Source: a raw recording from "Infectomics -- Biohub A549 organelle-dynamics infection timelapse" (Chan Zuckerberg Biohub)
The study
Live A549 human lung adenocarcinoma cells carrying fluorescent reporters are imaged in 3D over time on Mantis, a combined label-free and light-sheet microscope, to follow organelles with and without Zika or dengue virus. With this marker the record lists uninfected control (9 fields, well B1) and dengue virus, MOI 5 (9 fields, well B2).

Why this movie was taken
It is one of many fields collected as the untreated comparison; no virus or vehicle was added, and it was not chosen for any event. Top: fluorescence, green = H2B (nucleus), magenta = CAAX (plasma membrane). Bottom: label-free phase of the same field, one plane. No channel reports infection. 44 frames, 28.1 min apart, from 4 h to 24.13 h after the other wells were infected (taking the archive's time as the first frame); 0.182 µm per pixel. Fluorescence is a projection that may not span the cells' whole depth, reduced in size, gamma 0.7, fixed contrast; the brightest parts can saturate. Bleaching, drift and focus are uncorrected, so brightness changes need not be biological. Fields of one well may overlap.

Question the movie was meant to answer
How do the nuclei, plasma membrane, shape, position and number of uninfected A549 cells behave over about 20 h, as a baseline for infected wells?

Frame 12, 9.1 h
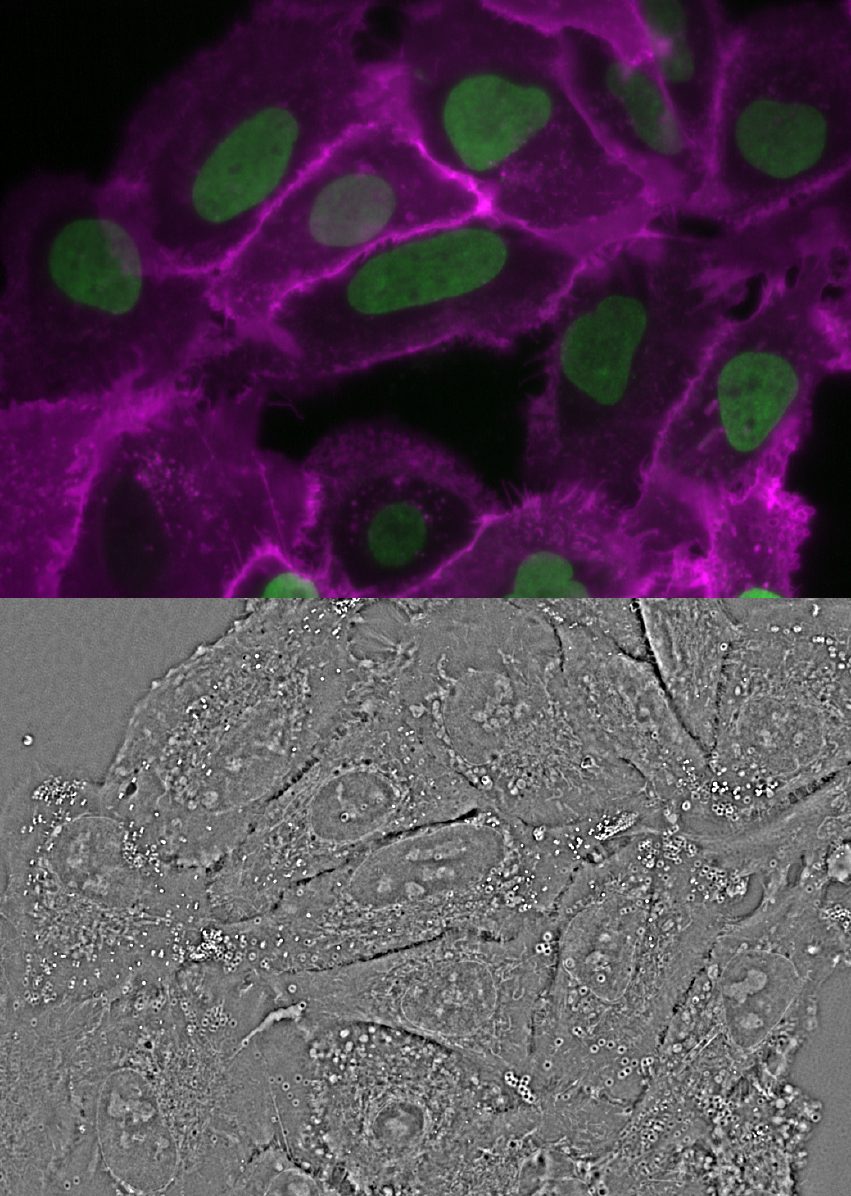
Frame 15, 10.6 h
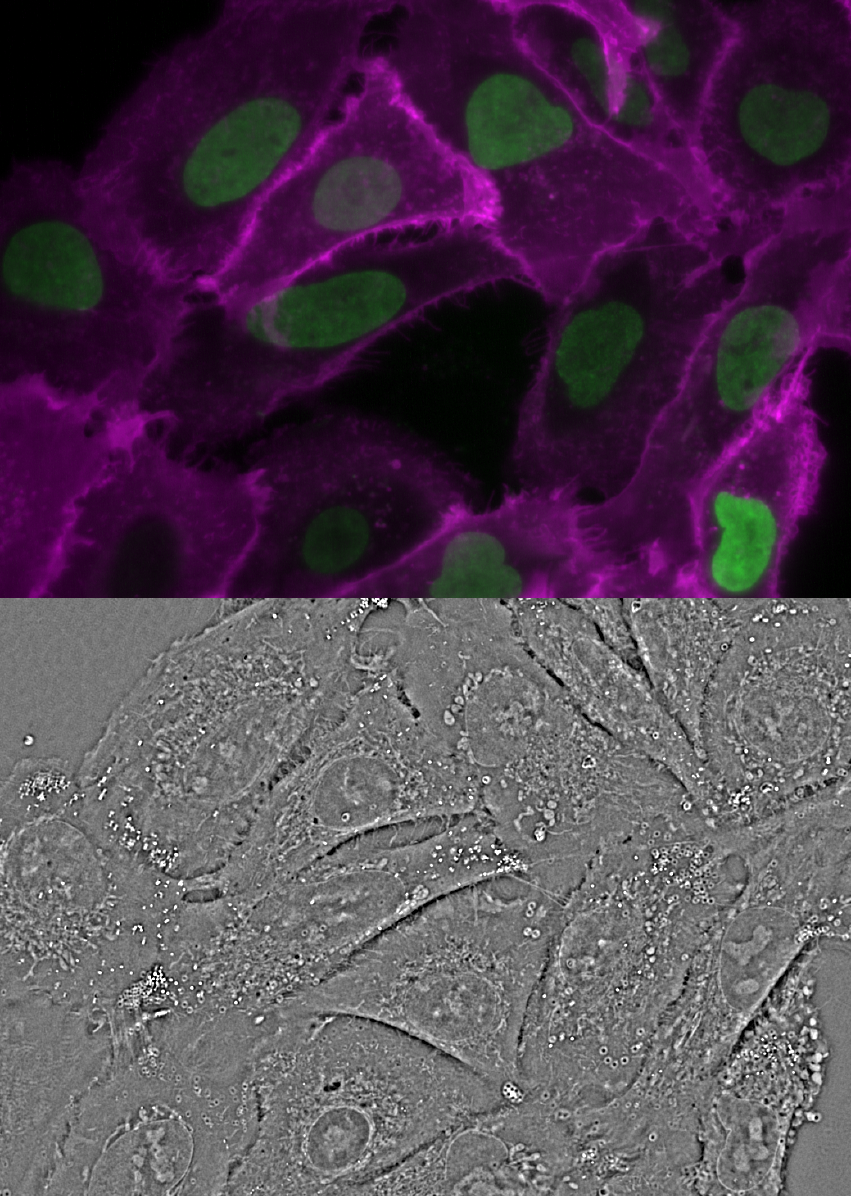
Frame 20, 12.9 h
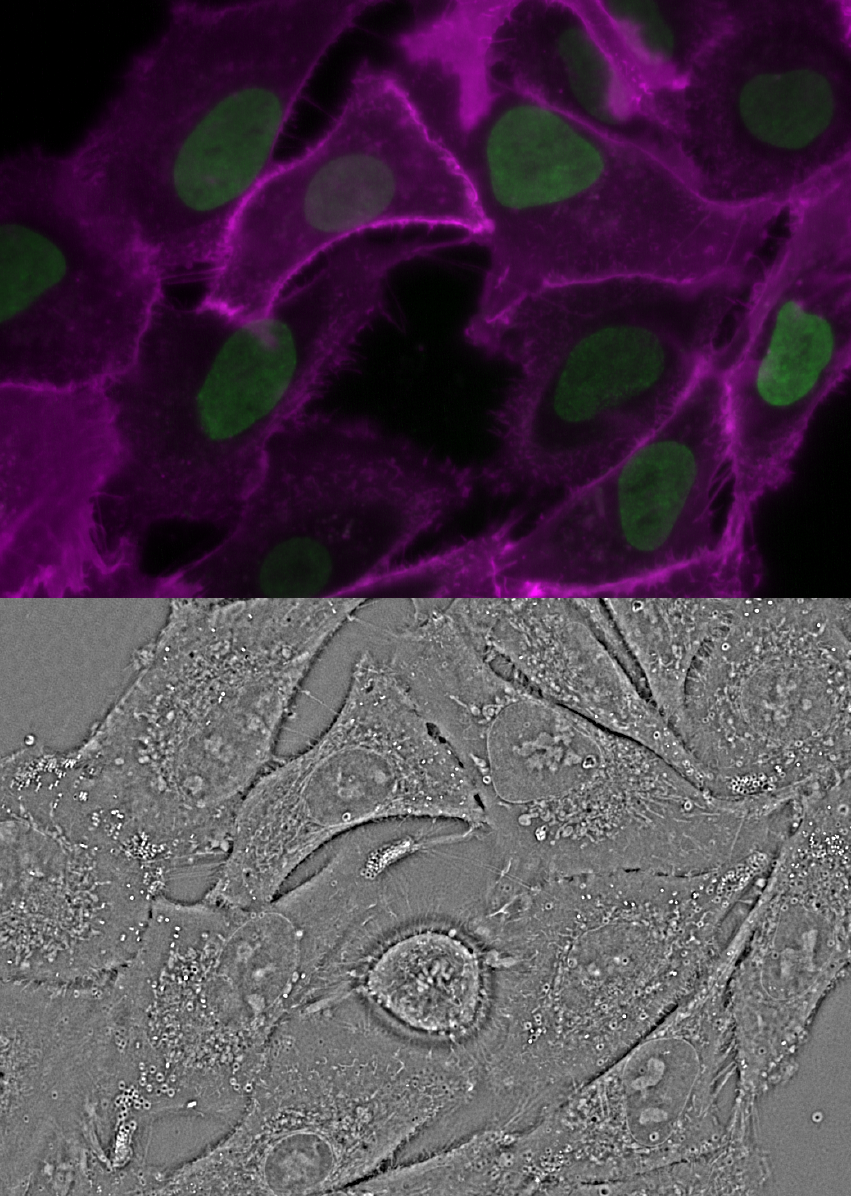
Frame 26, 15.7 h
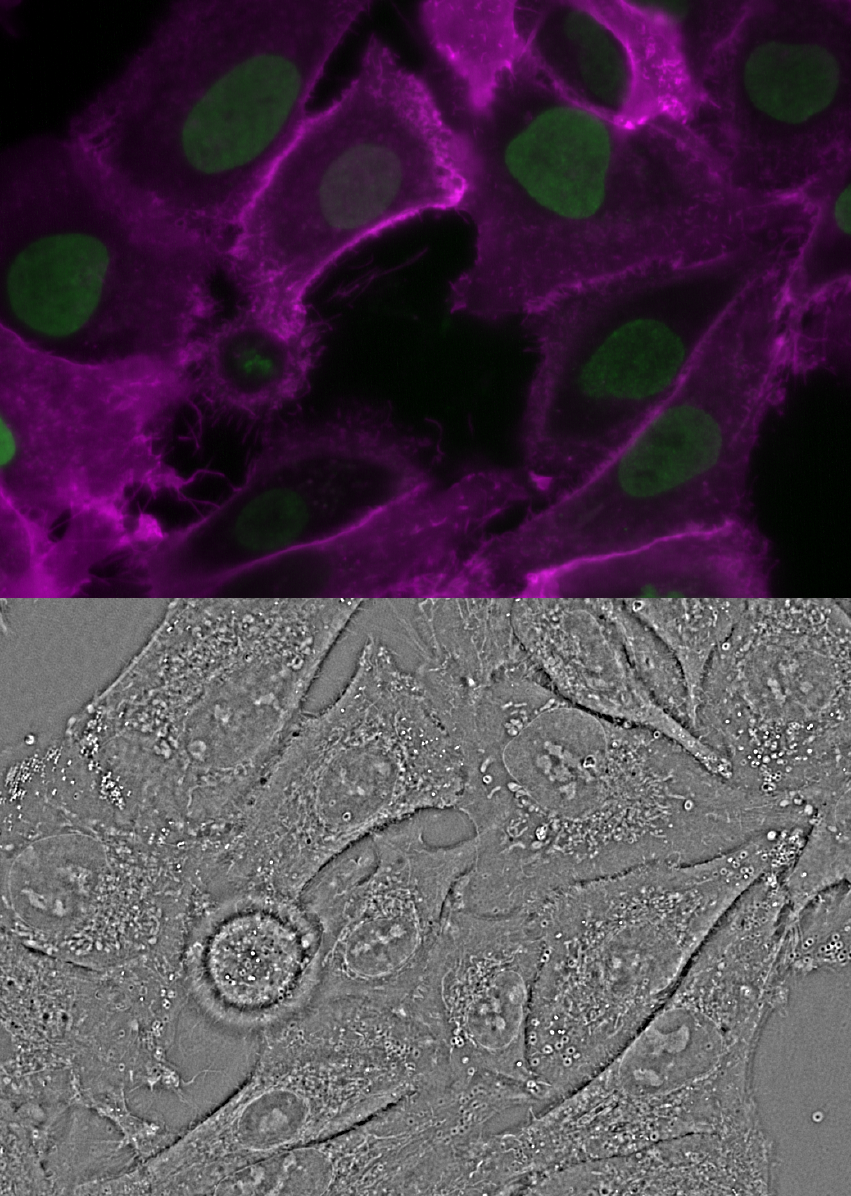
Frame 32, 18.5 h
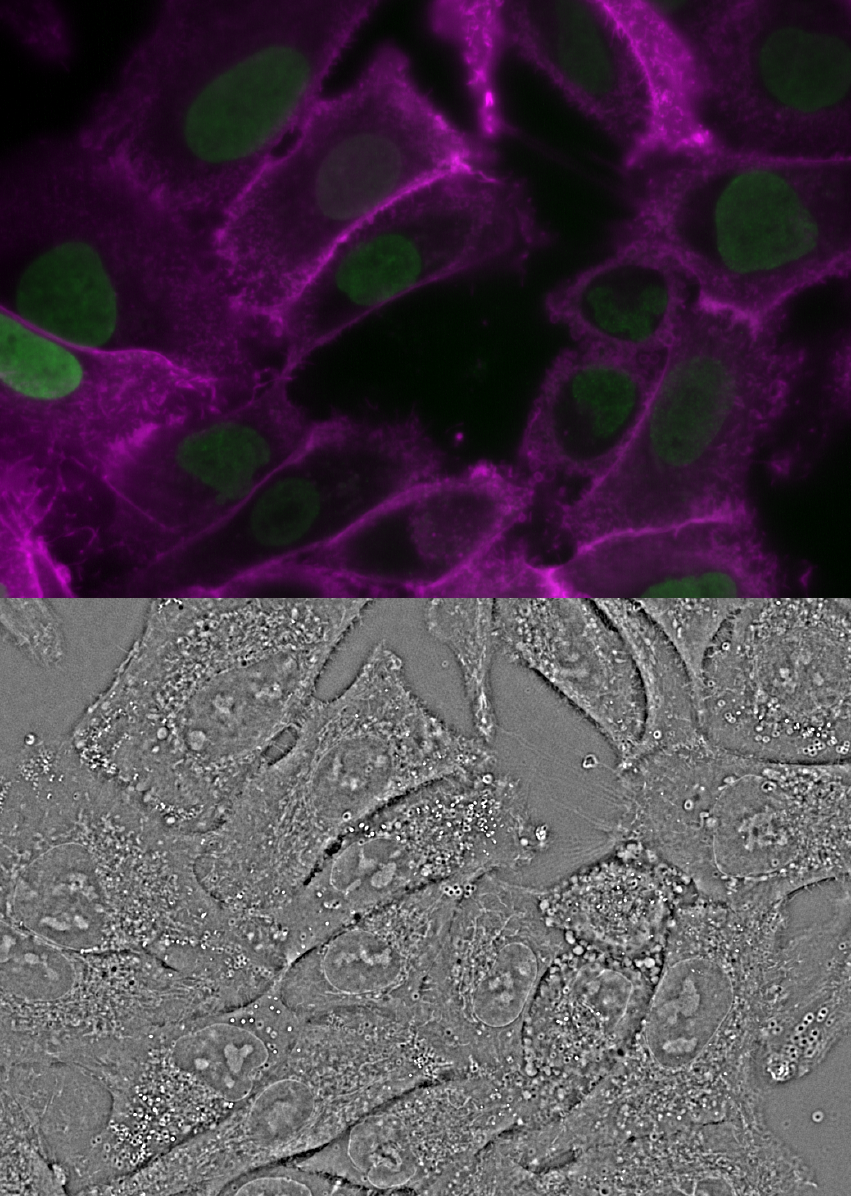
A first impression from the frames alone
Cells entering from outside the field carry brighter H2B than residents and then fade. Resident nuclei have dimmed markedly by 9.6 h, yet the entering nucleus is much brighter and then dims between about 10.6 and 14.3 h. A second bright nucleus appears at the left edge near 17 to 18.5 h. This is a natural internal control pointing to light-dose bleaching of the imaged area rather than biological loss of H2B. It also implies that residents and entrants have received different light doses, a possible hidden variable for stress, motility and division.

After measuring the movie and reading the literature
Newcomer cells brighter, perhaps because less bleached
In 26 of 28 cases, cells that crawled into view partway through filming had brighter nuclei than cells already there, probably because they had been bleached less by the microscope light, but they did not reliably fade faster afterwards.

Nuclear H2B should be a stable label, yet here it falls steeply. Unsaturated nuclei in view from the start keep about 40% of their signal by frame 5, 15% by frame 13 and 4% late on (six movies). Does the loss belong to the cells or to the light?

Cells crawling in offer a comparison, but the sharpest test did not work. If entrants are freshly exposed they should fade faster than their neighbours. With windows I chose by hand, 19 of 24 did. With automatic windows and nuclei wholly inside, only 6 of 12 did; allowing edge-cut nuclei, 15 of 23. The second planned test, double exposure where fields overlap, could not be run because no overlap was found.

What is seen is the brightness. The lower-right entrant is 3.5 times the resident median when fully inside, brighter than all eight residents then measured. It loses 16% per frame while neighbours lose 6%, at nearly constant nuclear area and without saturation. It fits the bleaching account well, in every window tried. The left entrant is also much brighter and fades, but is always cut by the edge.

Across six movies, two of them dengue, 26 of 28 curated entrants exceed the resident median and 15 exceed every resident, where about 5 are expected. I chose entrants by eye. Without that choice, the bright tail of edge nuclei is absent at the start and appears later, although the median does not shift.

Less prior bleaching remains the simplest account of the brightness, at about 70%. Entrants as high expressers, or noticed because bright, is the main rival at about 20%; the null fade test helps it. Entrants mostly lack the residents' early decay, and later arrivals tend to be dimmer (p=0.053). Cells outside the frame may therefore be partly exposed, or part of the early drop may be instrumental; neither was tested. A projection missing some depth could alter any single cell, but is unlikely to produce 26 of 28.

Light dose is not recorded, and its effects on stress, movement or division were not measured. Blue light alters motility in another cancer line, so caution is reasonable, but dimmed residents here still divide. The nearest paper opened corrects bleaching frame by frame; such a correction would probably mis-scale newcomers (inference).

This is probably ordinary bleaching, with a practical lesson: compare nuclear brightness between cells with similar time in view.

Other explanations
1. Entrants are high expressers or were noticed because bright: about 20% as the main cause. For: curation was not blind, expression varies several-fold, and entrants fade like residents in the unselected test (6 of 12 faster). Against: 26 of 28 brighter in six movies; bright edge tail absent at the start; track 20's fast fade. Resident brightness does not predict fade rate (rho -0.11, n=57; rho 0.21, n=45).

2. Brighter illumination or projection at edges: about 4%. Against: edge nuclei not brighter at f2-4; track 20 stays bright wholly inside. For: resident fade varies with x (rho -0.47, p=0.0003, n=57), though one of six movies shows the opposite; right-side entrants hint dimmer (p=0.09).

3. Global laser, focus or medium decline: about 4% as the main cause. It may contribute to the steep early drop, which would explain why later entrants lack it; it cannot alone make entrants brighter than neighbours.

4. Biological loss of H2B in residents: about 2%. No known reason for it to depend on time in view; division dilution does not apply to undivided track 4, which fades steeply.

Projection: a projection not spanning full depth could change brightness if a cell sits higher or moves in z. Raw stacks are unavailable, so this cannot be excluded for any one cell; it is unlikely to give 26 of 28. Fixed contrast and gamma were undone; averaging is not involved. Saturation at frame 1 would understate, not create, residents' early loss.

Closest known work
Nearest opened: PMC7871415 (passages), Miura, ImageJ bleach correction. Same: bleaching in time-lapse, corrected from mean intensity or frame histograms referenced to the first frame. Differs: the passages read do not treat cells with different exposure histories. What is left as new: only the count of entrants in this dataset; the principle is routine.

PMC8718804 (opened, passages): Alghamdi et al., blue light changes PC3 motility. Same: long imaging of motile fluorescent cancer cells. Differs: no entrant-versus-resident comparison; effect reported to depend on intensity rather than total dose, and mitotic timing was not sensitive.

PMC12738901 (not opened, abstract): PhotoFiTT, light-dose effects on mitotic timing and cell activity, under controlled exposure.

No paper using brighter entrants as a bleaching control was found; the search covers titles and abstracts only.

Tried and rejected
Fade test with hand-chosen windows (19 of 24) is demoted: automatic windows gave 6 of 12 and 15 of 23, and paired 8-frame ratios 7 of 18. Some automatic tracks are still imperfect (other6 track 56 and other8 track 65 rise, partly around division or overlap). Field overlap by registration: no reproducible offset; positive control 0.999. Automated edge-entry list mixed with fragments, so entrants were curated from labelled sheets. Median edge/interior brightness not informative. Entry side and x-dependence inconsistent. Stress, motility and division of entrants not measured.

